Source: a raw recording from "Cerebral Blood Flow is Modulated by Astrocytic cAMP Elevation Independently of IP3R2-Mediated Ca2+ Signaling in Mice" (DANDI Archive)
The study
The authors ask whether a rise in astrocyte cAMP changes brain vessel diameter, and whether that needs calcium release through IP3R2. A bacterial adenylyl cyclase that makes cAMP under blue light (bPAC) was expressed in mouse cortical astrocytes by AAV; astrocyte cAMP, calcium or labelled plasma was imaged.

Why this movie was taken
It is one of many recordings, from the comparison group for the bPAC mice; related control files use 200 ms, 1 s or 3 s pulses. Male C57BL/6j mouse, 11 weeks, ketamine-xylazine anaesthesia; somatosensory cortex from above, one-photon macroscope, 560 nm excitation. Left: fluorescence of Pink Flamindo in astrocytes, brighter as cAMP rises; vessels are dark, single cells unresolved. Right: smoothed change from the first 18 s (mid-grey none, white +13.1%, black -13.1%). Blood volume, movement and bleaching also alter brightness; neither motion nor bleaching was corrected. The clip runs 0 to 119.2 s, 150 frames, each averaging 4 raw frames (5 Hz), about 0.8 s apart. A 3 s blue pulse is expected at about 19 s, but its time is not stored or clearly visible in this file. Scale not recorded; the picture may be rotated or mirrored. The recording was not selected for its content and may be uneventful.

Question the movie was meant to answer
In a control mouse, does brightness over the cortex or its vessels change around or after the expected blue-light pulse, and if so when and where?

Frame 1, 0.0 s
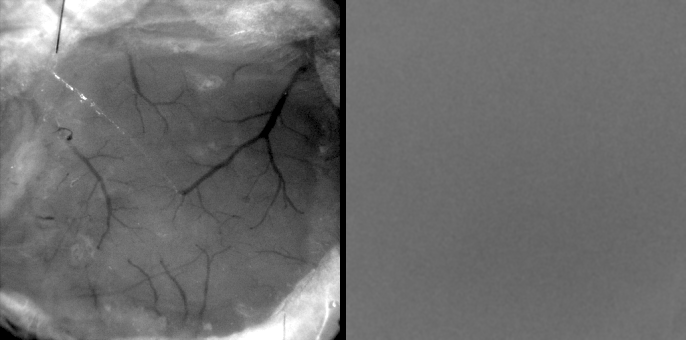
The astrocytes of this mouse's somatosensory cortex are at rest, before the expected pulse, and their Pink Flamindo gives a diffuse glow that pools many unresolved cells. Astrocytes make cAMP with adenylyl cyclases, largely downstream of Gs-coupled receptors such as those for noradrenaline, and phosphodiesterases break it down. Xylazine, an alpha-2 agonist, probably keeps noradrenaline release low here. Astrocyte endfeet wrap the brain's vessels, so a cAMP rise could plausibly reach the smooth muscle that sets vessel diameter.

Branching surface vessels, thick trunks thinning to fine twigs, stand out dark because haemoglobin absorbs the 560 nm excitation and blood holds no sensor. Arteries and veins cannot be told apart with confidence. More blood in the tissue would therefore dim the signal without any fall in cAMP.

As a comparison animal, this mouse presumably lacks working bPAC, so blue light should not drive cAMP synthesis. The recording tests whether light alone, or spontaneous vascular change, alters brightness.

At this moment the cortex sits about 2% below its own 18 s average, a little lower (about 2.6%) below its centre. Bone, which has no astrocytes, shares much of this offset at 1.0-1.6%, and no vessel pattern or local focus appears. Because the average includes everything in the first 18 s, one frame lying below it says little about low cAMP or extra blood.

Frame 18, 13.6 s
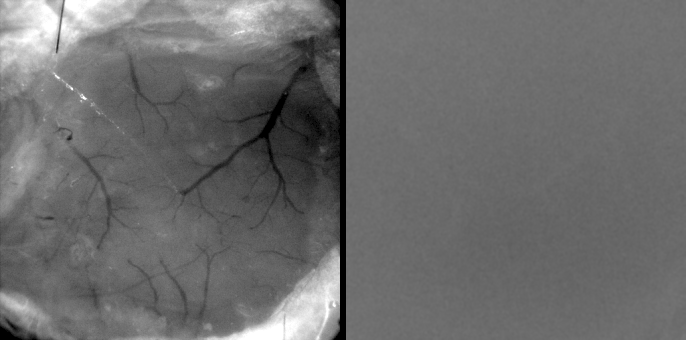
The astrocytes hold a steady resting signal over these 13.6 s, with no sign that their cAMP rises or falls. Pink Flamindo brightness stays about 2% below the reference across the cortex, drifting by less than 0.2%, with the same shallow dip toward the centre and below it. Synthesis by adenylyl cyclases and breakdown by phosphodiesterases are probably balanced under anaesthesia, though the pooled signal could hide small events in single cells.

The surface vessels keep their course and apparent width. A very faint lighter trace along the large branching vessel comes and goes, so it is more likely slight pulsation or tissue movement than lasting constriction.

An offset this constant, shared in part by bone, is unlikely to be a passing blood-volume fluctuation. Because the reference is the average of the first 18 s, brighter frames probably still lie ahead within that window, perhaps blue light arriving earlier than expected; if so, the offset says nothing about low cAMP.

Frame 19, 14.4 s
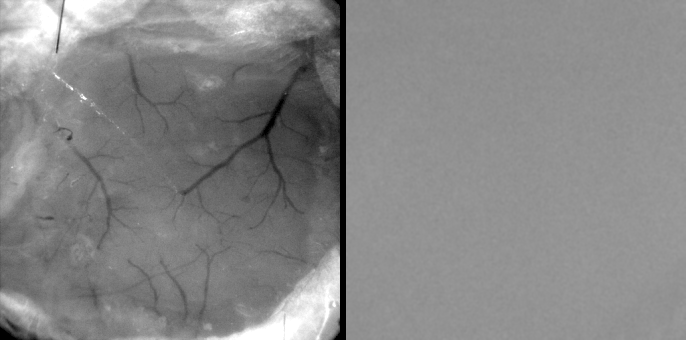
The astrocytes probably have not changed their cAMP yet, although the cortex brightens abruptly from about 2% below reference to about 2% above it within one 0.8 s step. The rise is broad: about 4-5% over the cortex and 2-4% over bone, and it includes the vessels. The vessels keep their apparent width, which argues against a sudden loss of blood volume.

Receptor-driven cAMP synthesis builds over seconds and would not brighten bone, so extra light fits better; in other work, cortical astrocytes needed more than 10 s of noradrenergic fibre stimulation before Pink Flamindo rose (PMC6981284). This is probably blue light starting several seconds before the expected 19 s, adding scattered light or directly excited fluorescence to the sensor signal.

The earlier dip toward the centre and below it has gone and is now slightly brighter than the top edge, as expected if added light raised the reference most there. With so many frames below average, still brighter ones probably remain before 18 s. Any astrocyte response is best judged after this step ends.

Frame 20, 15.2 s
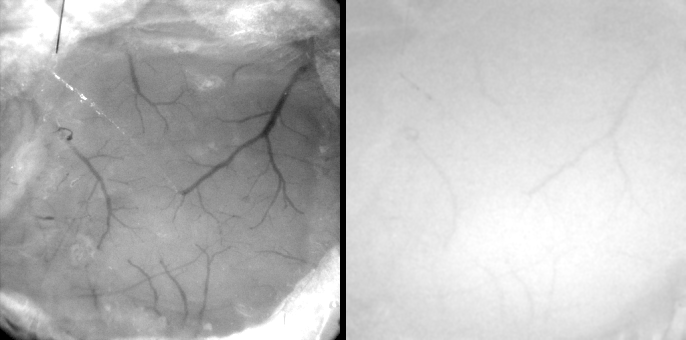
The astrocytes are now probably under full blue light, and nothing here requires a change in their cAMP. Brightness jumps to about 9-13% above reference, near the display's ceiling just below the centre of the cortex, and bone brightens too, to about 5-8%.

The previous frame's rise was roughly a third of this one, as expected if light came on near 14.9 s, late in that averaged frame. A 3 s pulse of this size would also raise the 18 s reference by about 2%, explaining the earlier offset. In another recording of this mouse, a 1 s blue pulse of known time brightens the cortex in almost the same pattern, which strongly supports light as the cause.

The vessels now show as slightly darker branches in the change map because they brighten about 1% less than the parenchyma. Haemoglobin absorbs blue light strongly and blood lacks sensor, so added light probably returns less from them. Dilation could leave a similar trace, but their widths look unchanged and all the main trees appear together within 0.8 s.

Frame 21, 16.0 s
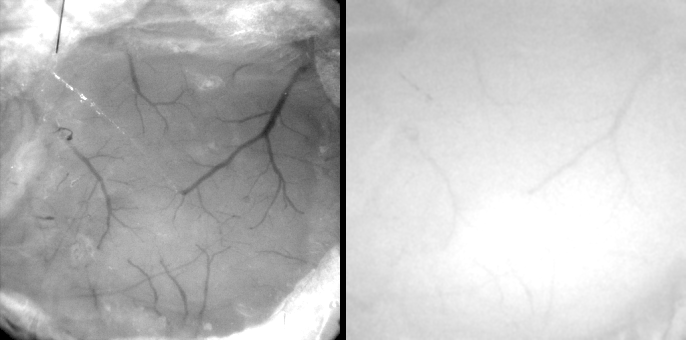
The astrocytes' signal keeps climbing, more slowly than in the previous step, and this extra climb belongs mainly to the sensor-bearing cortex. Unsaturated cortex gains about 0.4-0.7%, while bone gains under 0.1% and the top edge little more. The cortex below its centre now exceeds the display's +13.1% ceiling, so its peak is hidden.

A drifting lamp should have raised bone in proportion, so it is a poor explanation. The sensor itself is likelier: Pink Flamindo is built on mApple (PMC5544736), and other mApple-based sensors brighten under wide-field blue light without binding their ligand (PMC11095934). In cultured cells, though, blue laser light alone raised Pink Flamindo only a little (PMC5544736). A small real cAMP rise, perhaps from light or heat, cannot be excluded while the light is probably on.

The vessels keep their apparent width and still brighten less than the parenchyma, so the frames give no sign of constriction or dilation. Whatever remains once the added light ends will help separate these explanations.

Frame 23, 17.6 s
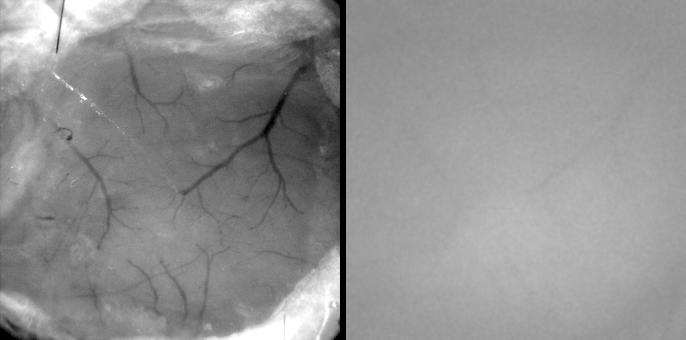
The astrocytes most likely lose the added blue light here rather than a burst of cAMP. Brightness holds near its peak until 16.8 s, then drops within one 0.8 s step to about 2-5% above reference over the cortex, with vessels and bone falling in the same step. Phosphodiesterases usually clear cAMP over many seconds, and clearance would not dim bone in step with the cortex.

Bone keeps roughly two fifths of its rise, which puts the light's end near 17.9 s, partway through this averaged frame and 3 s after its start. The cortex keeps more, nearer half, most of all below its centre, so this is not simply the same map scaled down. An extra signal of 1% or more seems to outlast the light where the sensor lies. Lingering sensor photoactivation would do this, and a small real cAMP rise could; the next fully unlit frames will show.

The vessels leave a fainter version of their dark trace and keep their course and apparent width, so no constriction or dilation is visible yet.

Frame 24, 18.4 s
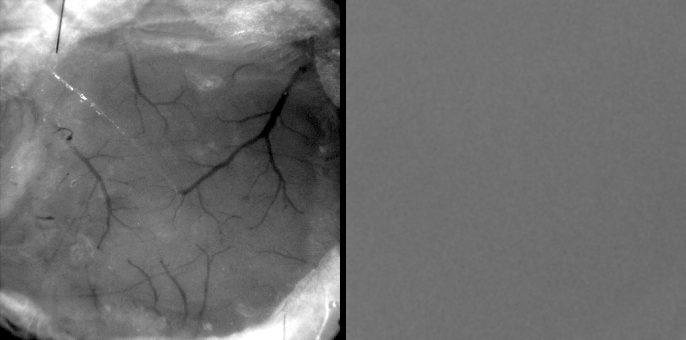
The astrocytes come out of the light with a small extra signal that bone does not share. Their Pink Flamindo falls to about 1.6-1.7% below reference, which is still about 0.5% above its pre-pulse level at the centre of the cortex and about 1% above it below the centre, while bone is back exactly to its starting level. The dip seen before the pulse is therefore filled in, and the map looks flat.

Added light is gone, so this remainder comes from the sensor-bearing tissue and is strongest where the light was strongest. Reversible photoactivation of the mApple core fits best; in a related sensor it outlasts blue light by hundreds of milliseconds (PMC11095934). A small, brief cAMP rise would look the same in one frame, but without working bPAC it is less expected, and astrocyte cAMP usually changes over many seconds.

The dark vessel trace has almost vanished with the light, leaving only about 0.1%, and the vessels keep their course and apparent width. That supports weaker brightening over blood rather than dilation. A vascular response is not excluded yet: in naive mice under ketamine-xylazine, blue light alone can dilate arterioles by relaxing their smooth muscle (PMC5290324). Such dilation would appear from here on as slow dimming along or around vessels.

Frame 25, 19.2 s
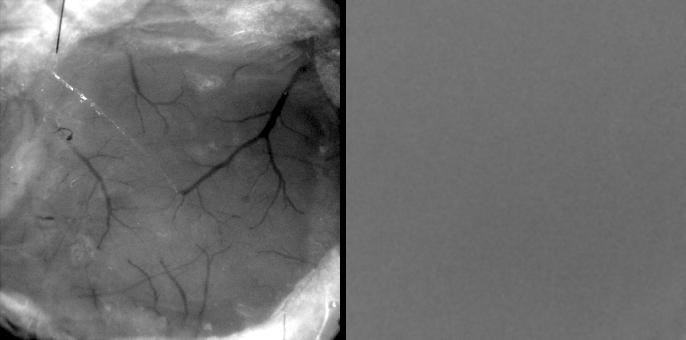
The astrocytes are nearly back at rest, and the extra signal that outlasted the light is fading. Over 0.8 s it roughly halves, from about 1% to 0.4% above the pre-pulse level below the centre of the cortex and from about 0.5% to 0.2% at the centre, while bone does not change. The shallow dip toward and below the centre therefore begins to return.

So fast a decay, in sensor-bearing tissue only, fits quickly reversing sensor photoactivation better than cAMP awaiting breakdown by phosphodiesterases, which usually takes many seconds. A brief cAMP rise is not strictly excluded. Early blood-volume dimming could look similar, but it would be expected to carry signal below the pre-pulse level, and the cortex has not yet reached that level. The vessels show no clear trace in the map and keep their apparent width, so no dilation is visible about a second after the light ended.

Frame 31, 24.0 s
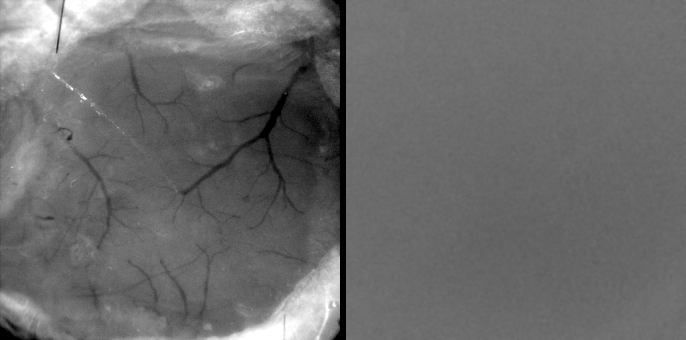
The astrocytes settle to rest within about 3 s of the light and stay there to 6 s, with no delayed rise in Pink Flamindo signal to suggest slow cAMP build-up. The cortex remains about 2-3% below reference. The dip below its centre deepens by a few tenths of a percent, mostly by 20-21 s, then holds within flicker.

That dip lies where the pulse had brightened the cortex most, and its depth is about what a pulse-raised reference would produce. The extra signal left after the light thus fades over about a second, too quickly for ordinary cAMP clearance. From 20.8 s cortex and bone both sit 0.1-0.2% under their pre-pulse levels, so this small difference is probably drift rather than blood volume or cAMP.

No second brightening comes between 19 and 22 s, supporting the step near 15 s as the actual pulse.

The clearest surface branches keep their width to within about 2%, and no dimming spreads along them, so no light-evoked dilation of large vessels is visible. Small arterioles could still change unresolved.

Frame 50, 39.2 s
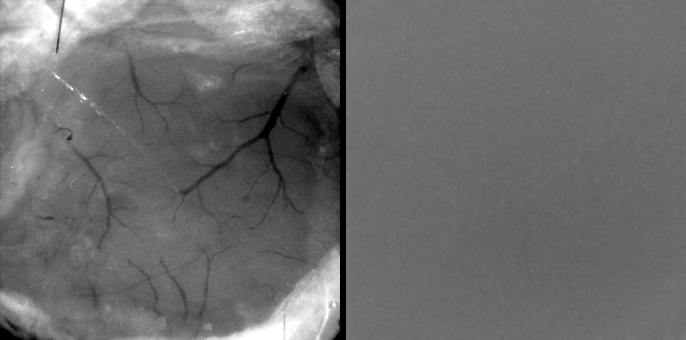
The astrocytes remain at rest up to about 21 s after the light ended, with Pink Flamindo steady near 2-3% below the reference and no delayed rise beyond flicker. Without working bPAC, their cAMP synthesis and breakdown probably stay balanced, so this control shows no slow response at this pooled scale.

The shallow dip below the centre of the cortex neither deepens nor recovers. Progressive bleaching should have deepened it, and a brief light-evoked rise in blood volume would be expected to fade, so the pulse-raised reference I favoured at 24.0 s now looks more likely still.

The surface vessels keep their apparent width, and no dimming spreads along them. A very faint lighter trace near the large tree in some frames is no stronger than those seen before the pulse, so it is probably slight movement. Dilation delayed by seconds is therefore not seen, although small changes in arterioles could go unresolved.

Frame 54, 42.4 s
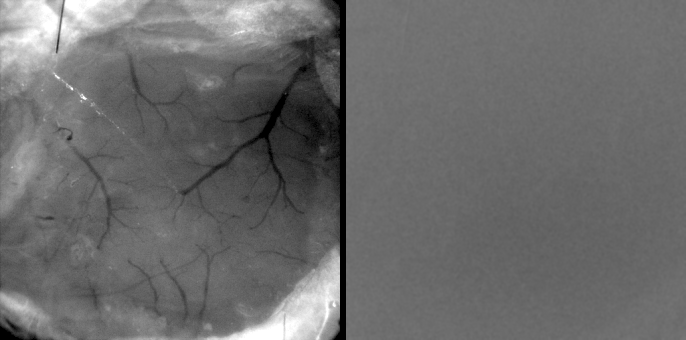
The astrocytes stay at rest through about 24 s after the light ended, with Pink Flamindo still roughly 2-3% below the pulse-raised reference and no change larger than flicker between frames. The dip below the centre of the cortex looks marginally more distinct in some frames, but without a steady trend, so it is not evidence of falling cAMP or rising blood volume.

The surface vessels keep their course and apparent width, and the faint lighter trace near the large tree at 39.2 s does not grow into a lasting change, which again fits slight movement.

In other work, light- or activity-driven dilation of cortical arterioles typically begins and peaks within seconds, so a late vascular response is becoming unlikely here. Changes in single arterioles or single astrocytes could still be lost at this scale.

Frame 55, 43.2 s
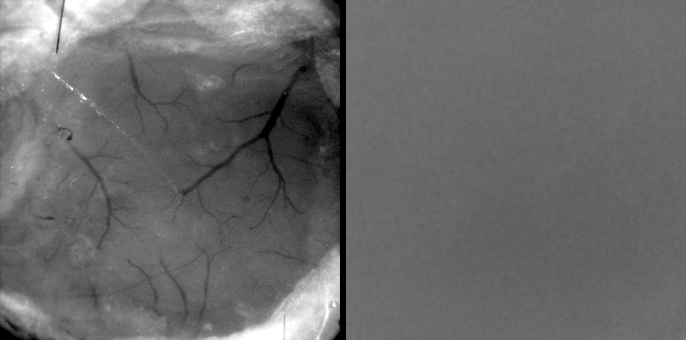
The astrocytes remain at rest about 25 s after the light ended, although the whole field dims at once. Pink Flamindo steps down by about 0.26% within 0.8 s, the largest single-frame change outside the pulse and more than four times ordinary flicker. Bone at opposite margins drops by the same amount as cortex and vessels, so the cause is probably a small fall in illumination or detection rather than in cAMP. A rise in blood volume would not dim bone equally.

The cortex now lies roughly 2.4-3.1% below the pulse-raised reference. The surface vessels keep their course and apparent width, and no branch pattern appears in the change map, as might be expected if the large vessel were dilating or constricting enough to resolve. The control cortex therefore still shows no delayed response.

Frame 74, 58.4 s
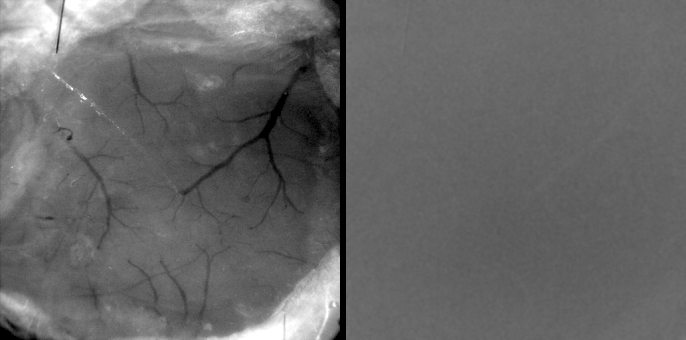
The astrocytes still show no delayed cAMP rise by about 40 s after the light ended. The small downward step at 43.2 s does not recover, and slow dimming continues, so the centre of the cortex now lies about 3.1%, and the tissue below it 3.5%, under the pulse-raised reference. That is about 0.6% dimmer than at 42.4 s, well beyond flicker. Bone dims by about 0.5% over the same time, so most of this is probably drift in illumination or detection. Only the remaining tenth or two of a percent could be sensor bleaching, slightly more blood or a small fall in cAMP.

A very faint lighter trace, under 0.1%, emerges along the large branching vessel from about 51 s and is present now. Constriction could lighten a vessel's edges, but the apparent width is unchanged. The thin dark line over bone, which is not cortical vasculature, shows a faint trace of its own and probably reports slight movement. Parenchyma bleaching a little more than sensor-free blood is another possibility. A vascular response to the light remains unsupported this late.

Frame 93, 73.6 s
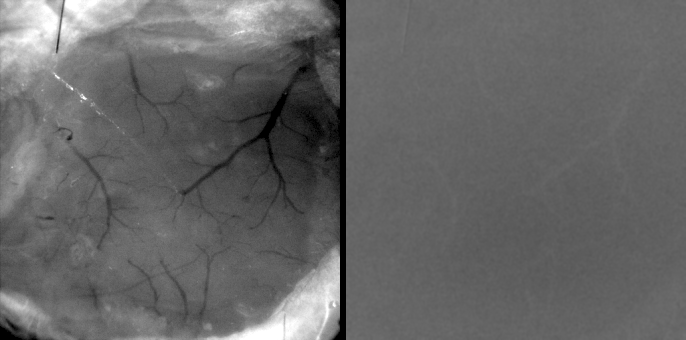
The astrocytes show no delayed cAMP rise about 55 s after the light. Pink Flamindo is about 3.2% below the pulse-raised reference at the centre of the cortex and 3.6% below it lower down. A second abrupt fall of about 0.2%, near 69.6 s, again includes bone and is probably instrumental.

The vessels now differ slightly from the parenchyma. The lighter trace reaches about 0.15% along the large vessel by 65.6 s, dips a little at 68.8 s and returns, and about half as much follows branches of several other trees. Sideways movement pairs a light edge with a dark one, as on the thin line over bone, but the vessels carry a single lighter line, so movement is unlikely to be the whole cause.

Sensor-bearing parenchyma bleaching slightly more than blood could explain the slow part, with small focus or pulsation changes adding fluctuation. Slightly less, or better-oxygenated, blood, which absorbs less at 560 nm, remains possible, but the clearest branch keeps its width to within about 1%. The late, gradual appearance gives no clear link to the pulse.

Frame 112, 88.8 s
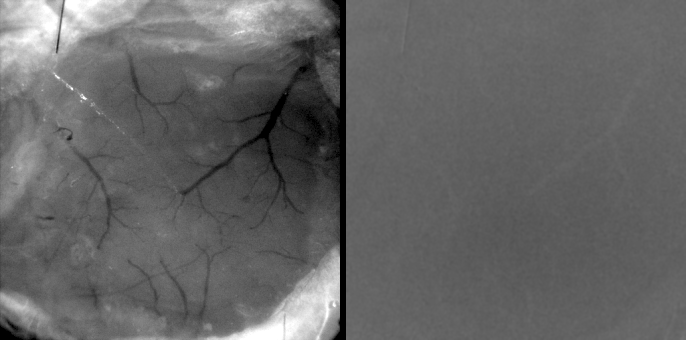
The astrocytes remain at rest about 71 s after the light, with no delayed cAMP rise. Pink Flamindo continues to dim slowly, to about 3.5% below the pulse-raised reference at the centre of the cortex and 3.9% below it lower down. Bone also dims, by 0.1-0.2% against about 0.25% over the cortex since 73.6 s, so drift shared by the whole field explains most of it and sensor bleaching may add a little.

The lighter trace along the large vessel has stopped growing. It weakens to about 0.1% at 78.4 s and is otherwise close to 0.17%, with a steadier 0.06-0.08% over the smaller trees. Bleaching cannot reverse within seconds, so small focus or tissue shifts with breathing probably cause the fluctuation, over a steady part that differential bleaching could supply. Spontaneous vasomotion, the slow rhythmic change in arteriole tone, is possible, but the clearest branches keep their width and nothing ties the trace to the pulse.

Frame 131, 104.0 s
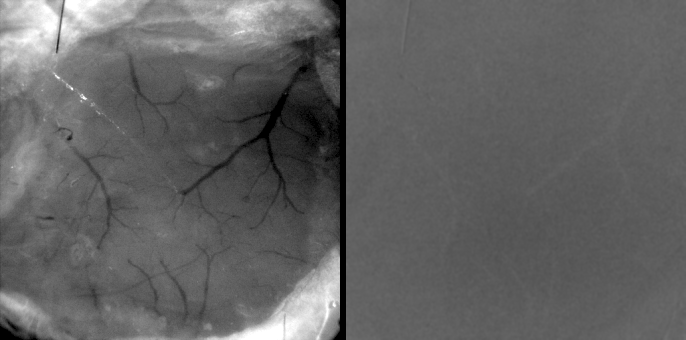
The astrocytes remain at rest about 86 s after the light, with no delayed rise in Pink Flamindo. The cortex is now about 3.8% below the pulse-raised reference at its centre and 4.2% lower down, some 0.3% dimmer than at 88.8 s. Bone dims by 0.2-0.3% over the same interval, so the change is probably mainly shared drift; sensor bleaching, slightly more blood or less cAMP could account for only a small remainder.

The lighter trace along the large vessel is nearly constant at 0.14-0.18%, slightly fainter at 96.0 s, and about half as strong along the smaller trees, so most of it is a steady component. Parenchyma bleaching more than sensor-free blood is a plausible source. The thin line over bone carries a paired light and dark edge, which shows that the field has shifted very slightly sideways, but the vessels' single lighter line is not that pattern. A slight loss of vessel blood volume or better-oxygenated blood remains possible, but the clearest branches do not narrow, and nothing links the trace to the pulse.

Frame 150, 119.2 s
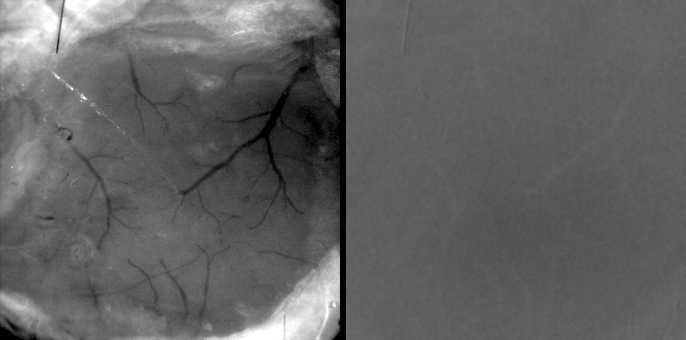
The astrocytes end the recording at rest, about 101 s after the light, with no delayed cAMP rise. Pink Flamindo lies about 3.9% below the pulse-raised reference at the centre of the cortex and 4.3% lower down. Since before the pulse the cortex has dimmed by about 1.4-1.6% and bone by 1.2-1.3%, so most of the fall is not specific to astrocytes.

The lighter trace along the large vessel varies around 0.17%: it rises briefly at 116.8 s, is weaker at 114.4 s and moderate now. Small tissue or focus shifts over a steady part from differential bleaching could explain it. Slow vasomotion cannot be excluded, but the clearest branches keep their width to within about 2%.

Over the whole movie, the only large change is the broad brightening from about 15 to 18 s, which bone shares and which is most likely the light itself. A smaller part, confined to sensor-bearing cortex, built up during the light and faded over a second or two, most likely by sensor photoactivation. This control therefore shows no lasting cAMP or vascular response at this scale, though events in single astrocytes or small arterioles could be missed.

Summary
Astrocytes make cAMP with adenylyl cyclases and clear it with phosphodiesterases. Their endfeet wrap vessels, so a cAMP rise could alter smooth-muscle tone. In this control cortex, pooled Pink Flamindo was steady until 13.6 s, about 2% below a reference raised by the pulse itself. Cortex, vessels and bone brightened together from 14.4 s, and parenchyma below the cortical centre exceeded the +13.1% ceiling by 16.0 s. The partly lit frames put the light at about 14.9 to 17.9 s, a 3 s pulse. Such abrupt changes, shared by bone, fit added blue light rather than cAMP synthesis and breakdown. A smaller part rose further during the light only in cortex, was still 0.5-1% above the pre-pulse level at 18.4 s, and faded by about 21 s; sensor photoactivation fits it best.

No second rise followed. The field dimmed slowly, with small steps at 43.2 and 69.6 s, leaving the cortex roughly 3-4% below reference by 119.2 s. Bone dimmed almost as much (1.2-1.3% against 1.4-1.6% since before the pulse), so this is mainly drift, not astrocyte signalling. The clearest surface branches kept their width to within about 2%, although a faint lighter trace along vessels became clearer late.

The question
Yes, brightness changes, but mainly as a broad step from 14.4 to 17.6 s, strongest below the cortical centre and weaker over vessels (15.2 and 16.0 s). This is almost certainly the pulse, about 4 s before the expected 19 s: its length is right, and another recording of this mouse shows nearly the same pattern during a timed 1 s pulse, although this file does not store the time. Frames from 20.8 to 42.4 s show no lasting cAMP-like rise or visible dilation. Afterwards the whole field, bone included, dims slowly, and a faint lighter trace, under 0.3%, follows the vessels from about 51 s, without clear link to light.

The movie answers partly: timing and place are clear, but saturation hides the peak, added light masks any response during the pulse, and small arterioles or single astrocytes could be missed.

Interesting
1. The cortical signal kept climbing between 15.2 and 16.0 s and left a remainder that roughly halved with each 0.8 s frame after the light. Bone showed neither, so lamp drift is a poor explanation (moderately sure). Two other control mice given 3 s pulses also show a remainder larger over cortex than at the field's edges. Pink Flamindo's mApple core probably photoactivates reversibly, as in a related sensor (PMC11095934); a brief cAMP rise is less likely, because noradrenaline-driven cAMP in cortical astrocytes takes tens of seconds to peak (PMC6981284). A cAMP-insensitive sensor mutant and sensor-free mice, at several light powers, would separate these.

2. The vessels brightened proportionally less than parenchyma during the light (moderately sure). Haemoglobin absorption and sensor-free blood probably explain this, so vessel contrast under blue light could mimic dilation. This matters because blue light alone can dilate arterioles in naive mice under ketamine-xylazine (PMC5290324), yet no dilation was resolved here. Labelled plasma and direct diameter measurements would test it.

3. Late in the recording, several vessel trees became about 0.1-0.2% lighter than the dimming parenchyma (119.2 s). Another recording of this mouse, with a 1 s pulse, shows a stronger trace of the same kind. Parenchyma bleaching more than blood is likeliest; vasomotion, less blood or better-oxygenated blood could contribute. The thin line over bone shows only a paired edge from slight sideways shift, so it does not explain the vessels. Confidence in a vascular cause is low. Motion-corrected recordings without a pulse, with plasma label and reflectance at two wavelengths, would tell.

